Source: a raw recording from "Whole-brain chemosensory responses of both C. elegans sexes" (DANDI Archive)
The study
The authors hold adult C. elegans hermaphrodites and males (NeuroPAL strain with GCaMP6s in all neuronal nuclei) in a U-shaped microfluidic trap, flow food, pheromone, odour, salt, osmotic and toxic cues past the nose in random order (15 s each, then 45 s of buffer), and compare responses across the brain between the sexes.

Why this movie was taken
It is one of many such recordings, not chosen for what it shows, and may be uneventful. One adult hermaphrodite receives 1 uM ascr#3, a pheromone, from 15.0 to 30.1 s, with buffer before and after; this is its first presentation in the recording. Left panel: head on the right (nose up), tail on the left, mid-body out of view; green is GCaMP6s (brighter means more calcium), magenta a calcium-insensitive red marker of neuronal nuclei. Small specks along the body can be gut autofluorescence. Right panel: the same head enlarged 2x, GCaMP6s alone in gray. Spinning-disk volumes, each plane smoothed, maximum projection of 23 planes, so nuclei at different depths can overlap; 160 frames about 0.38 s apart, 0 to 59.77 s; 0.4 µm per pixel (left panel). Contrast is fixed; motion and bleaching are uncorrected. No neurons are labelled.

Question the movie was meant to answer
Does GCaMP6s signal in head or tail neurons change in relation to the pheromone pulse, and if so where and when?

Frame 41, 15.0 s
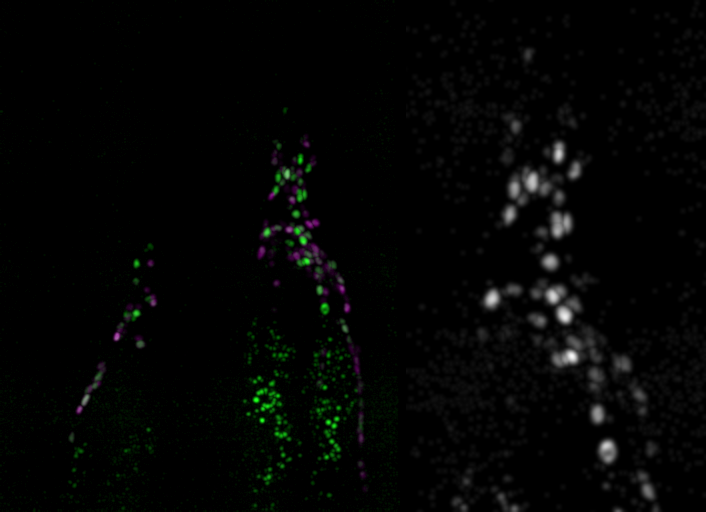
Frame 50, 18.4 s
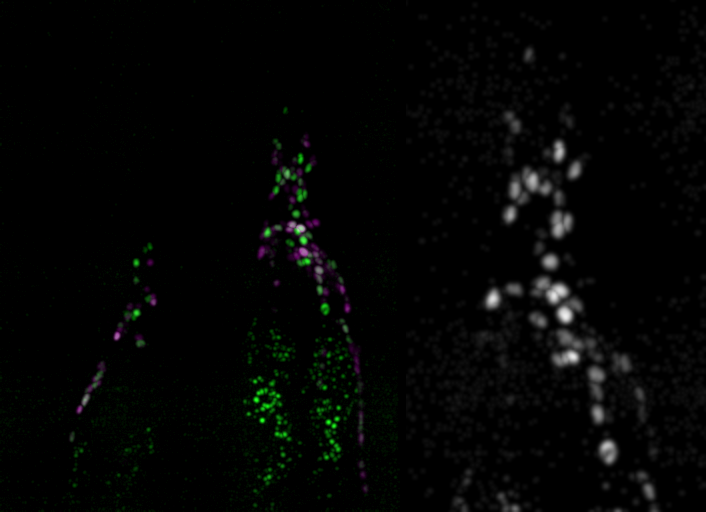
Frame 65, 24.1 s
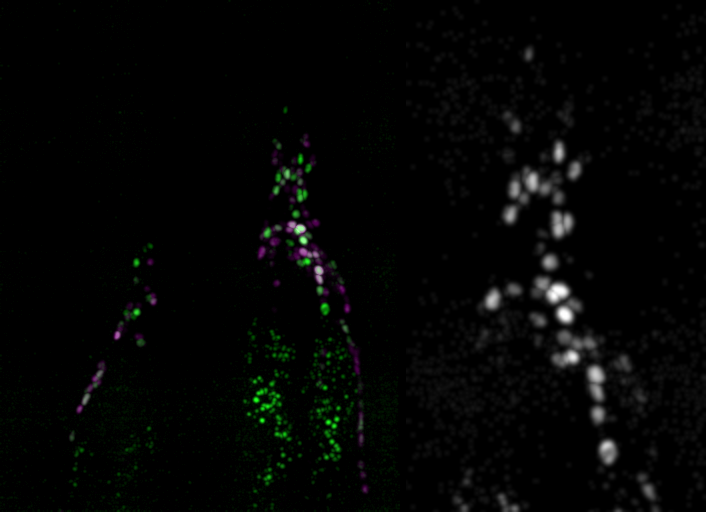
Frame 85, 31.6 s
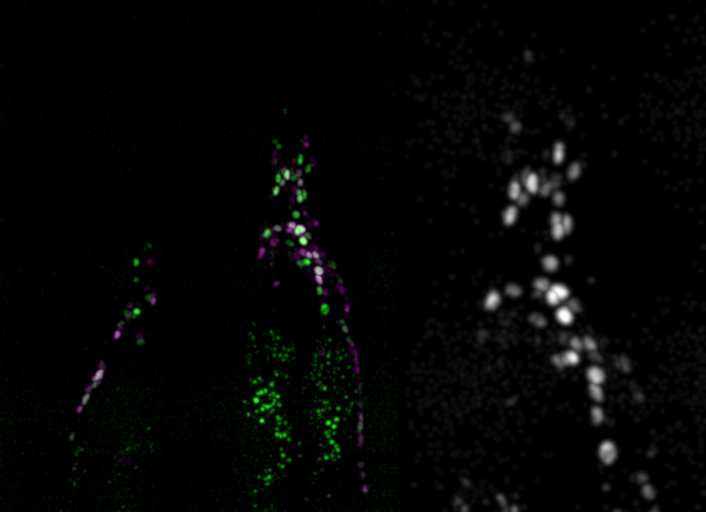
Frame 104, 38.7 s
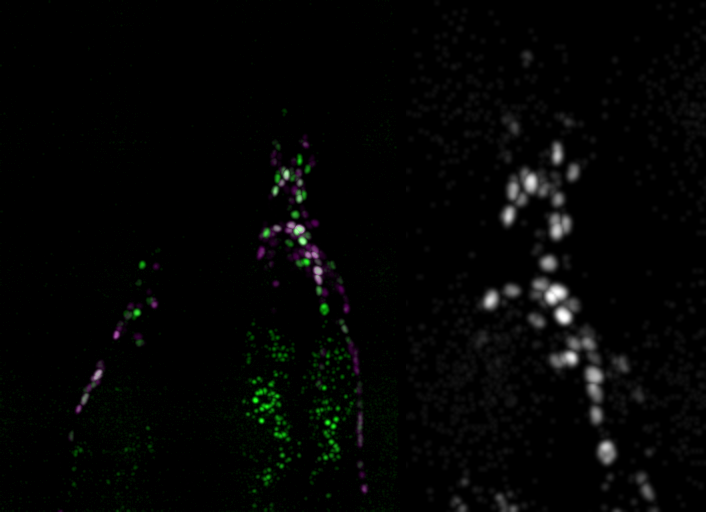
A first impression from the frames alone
One head neuron is active almost only during the ascr#3 pulse, unlike its persistent neighbours. Seen: the nucleus is dim at 15.0 s, among the first to brighten (about 16.2 s), peaks near 20 s, falls while ascr#3 is still present and is back at baseline by about 35 s. The ring-side cells and file pair stay bright to 59.8 s. Established: adapting sensory neurons and phasic interneurons can peak early and decay during a maintained stimulus. Inference: of all the changing cells, this one best fits a cue-driven response, possibly the trigger of the lasting state. It could instead be a transition neuron that fires briefly at any network switch. Its identity is unknown.

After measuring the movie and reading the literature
One head neuron fires around a pheromone pulse
In one worm given one 15-second pheromone pulse, one unidentified head neuron lit up within about a second, faded faster once the pulse ended and was silent within about 10 s, while several neighbours stayed active; whether the pheromone itself caused this could not be tested.

What could not be tested comes first. This is 1 cell of 75 head signal peaks, in 1 pulse and 1 worm. No later ascr#3 pulse, buffer-only switch, spontaneous switch of this worm or neuron identity was available, so cause is open.

What is seen is solid. While much of the head switches to a lasting state, one nucleus is silent for 15 s, starts to brighten 0.8 s after the valve, is half-way up at 16.7 s (17.9-20.0 s for four cells that stay on), sags to about half of its rise by 26-30 s and is at baseline by 34-40 s. The first reader saw it correctly, except that a second, later and weaker nucleus also follows the pulse.

The best hint that it follows the cue is how it ends: in magenta its decline steepens at 30.1-31.0 s depending on the fit window, against a pulse end of 30.1 s. Of 40 changing cells only it and the second nucleus turn sharply downward then. In the unclipped green the steepening is present but its time is loose (intervals reaching 22-32.7 s).

Evidence against: the same criterion finds similar cells with OP50 (1 of 60) and strong isoamyl alcohol (3 of 47), so the shape is not special to ascr#3; and single transients begin before the cue in two other movies, so brief activity needs no cue. One ring cell starts in the same volume, and several cells were falling before 15 s. 'Trigger' is not supported. I put cue- or valve-driven at 0.65 and an ascr#3-specific sensory neuron at 0.25. ADL, known for ascr#3 avoidance and connected to AVA and AVD, is a candidate from the literature only.

Could processing have made it? Maximum projection can merge two nuclei at different depths, so 'one cell' is likely, not proven. Drift, smoothing and display do not explain a local event seen in both channels with stable neighbours. Clipping hides the magenta peak until 24.1 s, so decay before then rests on green. A one-minute excerpt hides whether the cell fires at other times. Magenta, described as calcium-insensitive, varies more than green in 6 of 6 movies, and green changes are about 5-7% of it: the labels seem exchanged, so amplitudes in the gray panel are unreliable, though the timing stands.

Nearest opened work, PMC13661047, already describes ON sensory cells beside long-lasting command activity. The source paper was not accessible (a check is the record only). This is a real but ordinary kind of response.

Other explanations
1. Transition neuron, or a transient that coincides with the pulse by chance (0.3). For: single transients start before the cue in 2 of 5 other movies; a nucleus about 8 px from the mapped place is briefly brighter at a NaCl-timed switch, mapped from only two landmarks; one ring cell starts in the same volume. Against: decay steepens near pulse end while persistent cells do not; but that rests on one trace.
2. Flow, pressure or valve response (about 0.2, part of the 0.65). For: timing follows the valve; no buffer control; similar cells under other cues. Against: nothing decisive.
3. Focus, motion or overlap (0.05). Against: static controls flat, target position stable, both channels agree. Not excluded: two nuclei at different depths.
4. Channel labels exchanged (0.85). Changes amplitudes and which cells look dim, not the existence or timing of this event.

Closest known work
Nearest opened: PMC13661047 (passages): whole-head imaging with bacterial pulses finds ON and OFF sensory clusters beside long-lasting AVA and RME clusters only weakly correlated with stimulus onset. Same: a pulse-following cell beside persistent cells. Differs: bacteria, many animals, named command cells. Left as new: only this one unidentified cell with one ascr#3 pulse.
PMC8045692 (opened): review; ADL mediates avoidance of high ascr#3; ADL pheromone responses are modulated by NPR-1 and sexually dimorphic, citing Jang et al. 2012 (not opened). Differs: named cell; no joint network state.
PMC13439940 (opened): states that acute ascr#3 avoidance goes through ADL, which connects to AVA and AVD. Differs: mating study, no whole-brain traces.
PMC6719183 (opened): review; ADL senses ascr#3; ASK calcium falls to ascarosides. PMC11269235 (opened): ADL and ascr#3 avoidance, behaviour. PMC11228852 (opened): a NeuroPAL strain with GCaMP6s, tagRFP-T and some of tagBFP2/cyOFP/mNeptune per neuron; background for the channel problem.

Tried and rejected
Drift, repeated frames and focus as causes. 'Only one such neuron': rejected. 'Clearly first': unresolved, tied onset with one ring cell. 'A switch cell would not bend at pulse end' as proof: downgraded; bend moves 30.1-31.0 s with window and is loose in green. Earlier reading of the NaCl nucleus as a repeat: downgraded, it fails the criterion. PCA: two components explain 81% of the target, PC1 alone 0%; uninformative on cause because PC2 follows the pulse. Magenta as a calcium-free reference: rejected. Checks (array size) and 13 (memory) failed partway and were rerun as 7 and 15. A last search was refused, none left.

